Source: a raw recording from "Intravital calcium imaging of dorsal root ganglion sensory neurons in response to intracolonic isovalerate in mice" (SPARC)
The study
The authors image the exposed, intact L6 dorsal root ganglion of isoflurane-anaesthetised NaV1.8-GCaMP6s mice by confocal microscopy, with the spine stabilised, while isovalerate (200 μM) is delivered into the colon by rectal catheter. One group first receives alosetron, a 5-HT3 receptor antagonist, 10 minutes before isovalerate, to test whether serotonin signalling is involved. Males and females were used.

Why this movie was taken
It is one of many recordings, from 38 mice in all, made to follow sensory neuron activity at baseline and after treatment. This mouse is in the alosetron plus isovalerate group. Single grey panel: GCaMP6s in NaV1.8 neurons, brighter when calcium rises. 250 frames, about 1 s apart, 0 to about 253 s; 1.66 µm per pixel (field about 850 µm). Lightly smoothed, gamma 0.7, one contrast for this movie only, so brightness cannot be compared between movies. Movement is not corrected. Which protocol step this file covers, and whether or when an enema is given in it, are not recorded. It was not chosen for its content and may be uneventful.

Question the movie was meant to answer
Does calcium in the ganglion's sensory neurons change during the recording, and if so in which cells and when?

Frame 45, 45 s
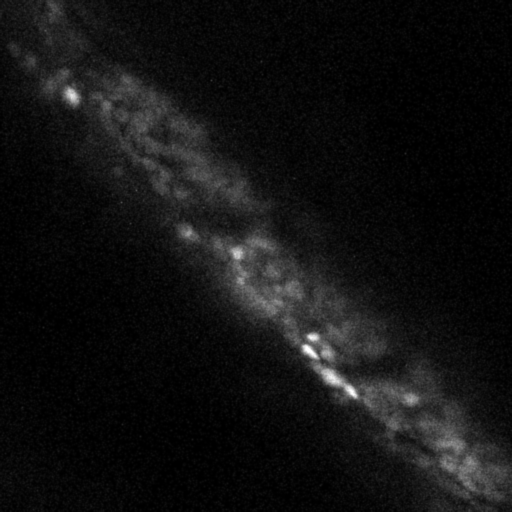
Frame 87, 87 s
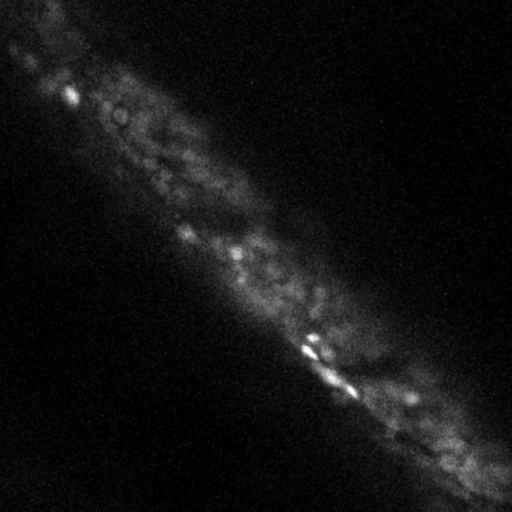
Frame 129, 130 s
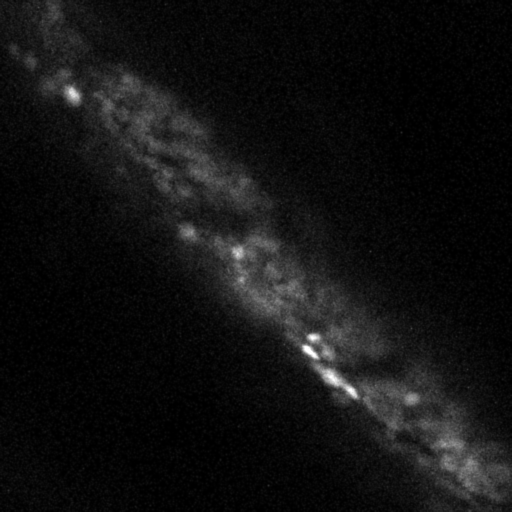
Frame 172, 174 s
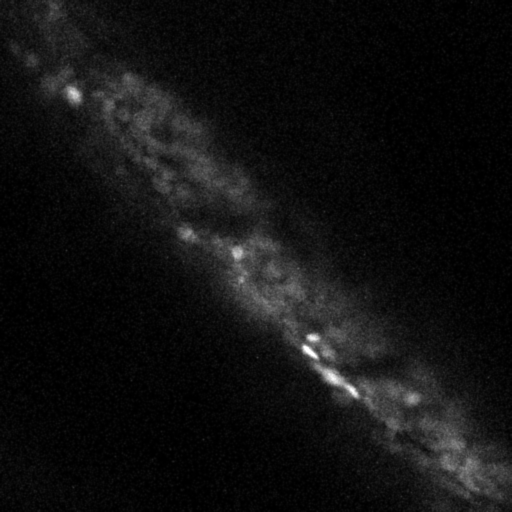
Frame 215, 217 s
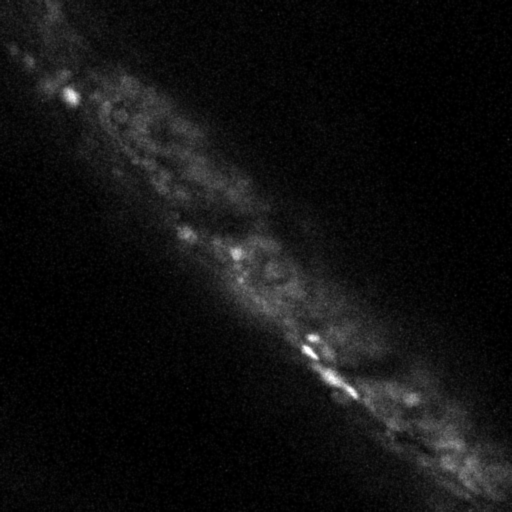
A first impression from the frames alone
Two well-separated neurons pulse at nearly matching times through the recording. The noted event times line up: the upper small soma fires near 24, 82-86, 133-139, 244 and 249 s, and the neuron on the other side of mid-ganglion pulses near 27, 87-88, 146 and 245 s. Every pulse of the second cell falls within about 10 s of an event in the first, three of them within a few seconds, and the irregular long gap after about 146 s appears in both. Independent intrinsic oscillators would not be expected to share an irregular gap. Inference: both may receive a common slow peripheral drive, such as contraction of colon or bladder or a slow vascular or anaesthetic rhythm. Their durations and exact order differ, so coincidence among several active cells is possible. The match was found after the fact.

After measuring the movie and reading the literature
Two neurons' matching pulses: no proof of linkage
Two sensory neurons about 0.3 mm apart in a living mouse ganglion do pulse repeatedly at roughly similar times (4 of 4 pulses of one, but only 4 of 6 of the other, have a partner within ten frames), yet this is no better than expected once the choice of pair is counted, and it did not recur in a second recording of the same mouse.

The claim that these two neurons are linked did not pass its main test, so that comes first. The pair was chosen after looking. Among five repeatedly pulsing cells it is the only one of 20 ordered pairs below p=0.05, and when all cells are shifted independently a match this good turns up 18% of the time. Nor did it recur in the one other recording of this mouse that could be opened.

The pulses themselves are real. Each is a compact soma whose signal rises about 35-90% while its surroundings change by 12% or less. One peaks at frames 1 or earlier, 25, 86, 135, 246 and weakly at 219; the other, 317 µm away, at 28, 87, 145 and 241. All four pulses of the second have a partner within ten frames; only four of six of the first do. The first leads by 3, 1 and 10 frames, then trails by 5. The weak event at 219 spoils the shared gap.

In Image8, registered to this field, the second neuron pulses six times while none is detected at the first one's mapped place. Adding the first neuron's own transients back showed that its three larger pulses would have been found every time, but the frame-246 pulse in 17 of 27 placements and the weakest in 5 of 27. Local texture is unchanged (ratio 1.08), which argues against gross defocus. One event beside the mapped point, at frames 28-29, could be the first neuron slightly displaced; it has no partner in the second.

Some evidence runs the other way. Uncorrected p is 0.02-0.05, the match survives dropping the frame-87 pair (p=0.04), and correlation is 0.30 outside the busy period. Across five movies, 17 of 192 ordered pairs coincide against 7.5 expected (p=0.01). Repeat pulsers are therefore not wholly independent. Shared epochs of activity, like that in frames 70-120 here, are a likely reason, but that is inference: enema timing is unknown. This movie alone shows no excess (1 of 20 against 0.8).

The best account is loose overlap of sporadically active cells, perhaps helped by a common busy period. A shared visceral drive is untested, since neither colonic nor bladder pressure was recorded. The nearest opened paper, PMC12140901, describes clustered firing of adjacent injured neurons, never in uninjured ganglia; PMC11017743 describes sporadic spontaneous pulses. Nothing new is established. 'Not real' here means that linked timing is not shown, not that the pulses are absent or that independence is proved. The dataset record does not mention pair timing, and no source paper could be read.

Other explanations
1. Shared epochs of raised activity (about 20%): of the 24 other detected cells, 3-6 are active at a time in frames 70-120, near 0 otherwise. Enema or colonic event is inference; timing is not recorded. For: it would also account for the pooled excess (17 of 192). Against: it covers only 1 of the 4 matches (86/87).
2. Shared slow colon or bladder drive specific to this pair (about 10%): not excluded, since H could be silent in Image8 for other reasons. Against: variable lag, no recurrence. Cannot be tested without colonic and bladder pressure. Rat bladder transients run near 8.5/min, much faster than the 50-100 s intervals.
3. Vascular or anaesthetic rhythm (about 3%): surrounding rings hardly change. Fast motion has a period near 3.2 frames, possibly aliased breathing. A blurred spot outside the edge brightens about every 50 s (40, 83, 134, 189, 242), but does not lock significantly to H (p=0.11) or B2 (p=0.28). No vessel signal was available.
4. Motion, focus or processing artefact (about 2%) for the pulses.

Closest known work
Nearest: PMC12140901 (passages opened): in vivo DRG imaging; adjacent neurons fire in clusters after nerve injury, triggered by vessel movement via Piezo2; never seen in sham or uninjured ganglia. Same: co-timed spontaneous DRG pulses. Differs: here two cells 317 µm apart, no nerve injury known, loose timing.
PMC11017743 (passages opened): spontaneous GCaMP6s transients in single L4 DRG neurons, silenced by nerve lidocaine. Same: sporadic pulses. Differs: inflammation model; no pair timing in passages read.
PMC5739434 (passages opened): rat L6 bladder afferents lock to transient pressure rises (75.9% of A-delta, 10.3% of C fibres). Same: possible common visceral drive. Differs: nerve recording with pressure, faster rhythm.
PMC6513768 (keyword passages only; abstract): ex vivo colorectal afferent somata, evoked responses; keyword hits were references only.
Left as new: nothing established.

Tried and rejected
Could display processing have made it? Frames are single confocal planes, 1 per second, every frame kept, lightly smoothed with gamma 0.7 undone before measuring; no projection or time averaging is recorded. Light smoothing cannot link cells 191 px apart, and there are no duplicate frames. Motion correction and ring subtraction do not remove the pulses. Selecting the pair afterwards, however, could by itself produce the apparent match.
Rejected: tissue-wide artefact. Correlation p=0 with near shifts excluded, not used because 74 of 325 pairs score as well. Common pacemaker with the blurred spot: not significant. My earlier statement that other movies' pair counts were roughly chance was wrong: pooled, they exceed it (Image8 alone 9 of 110 versus 4.2, p=0.033).
A check registration failed on a library argument. Positions 4-6 px from mapped H in Image8 show one event at frames 28-29 (z 5.5-7.4); it may belong to the neighbouring active cell or to H itself, and no B2 event lies within 10 frames of it. Neighbour I shows one weak event and J none there, so they are poor focus controls; texture at J is lower in Image8 (0.70).

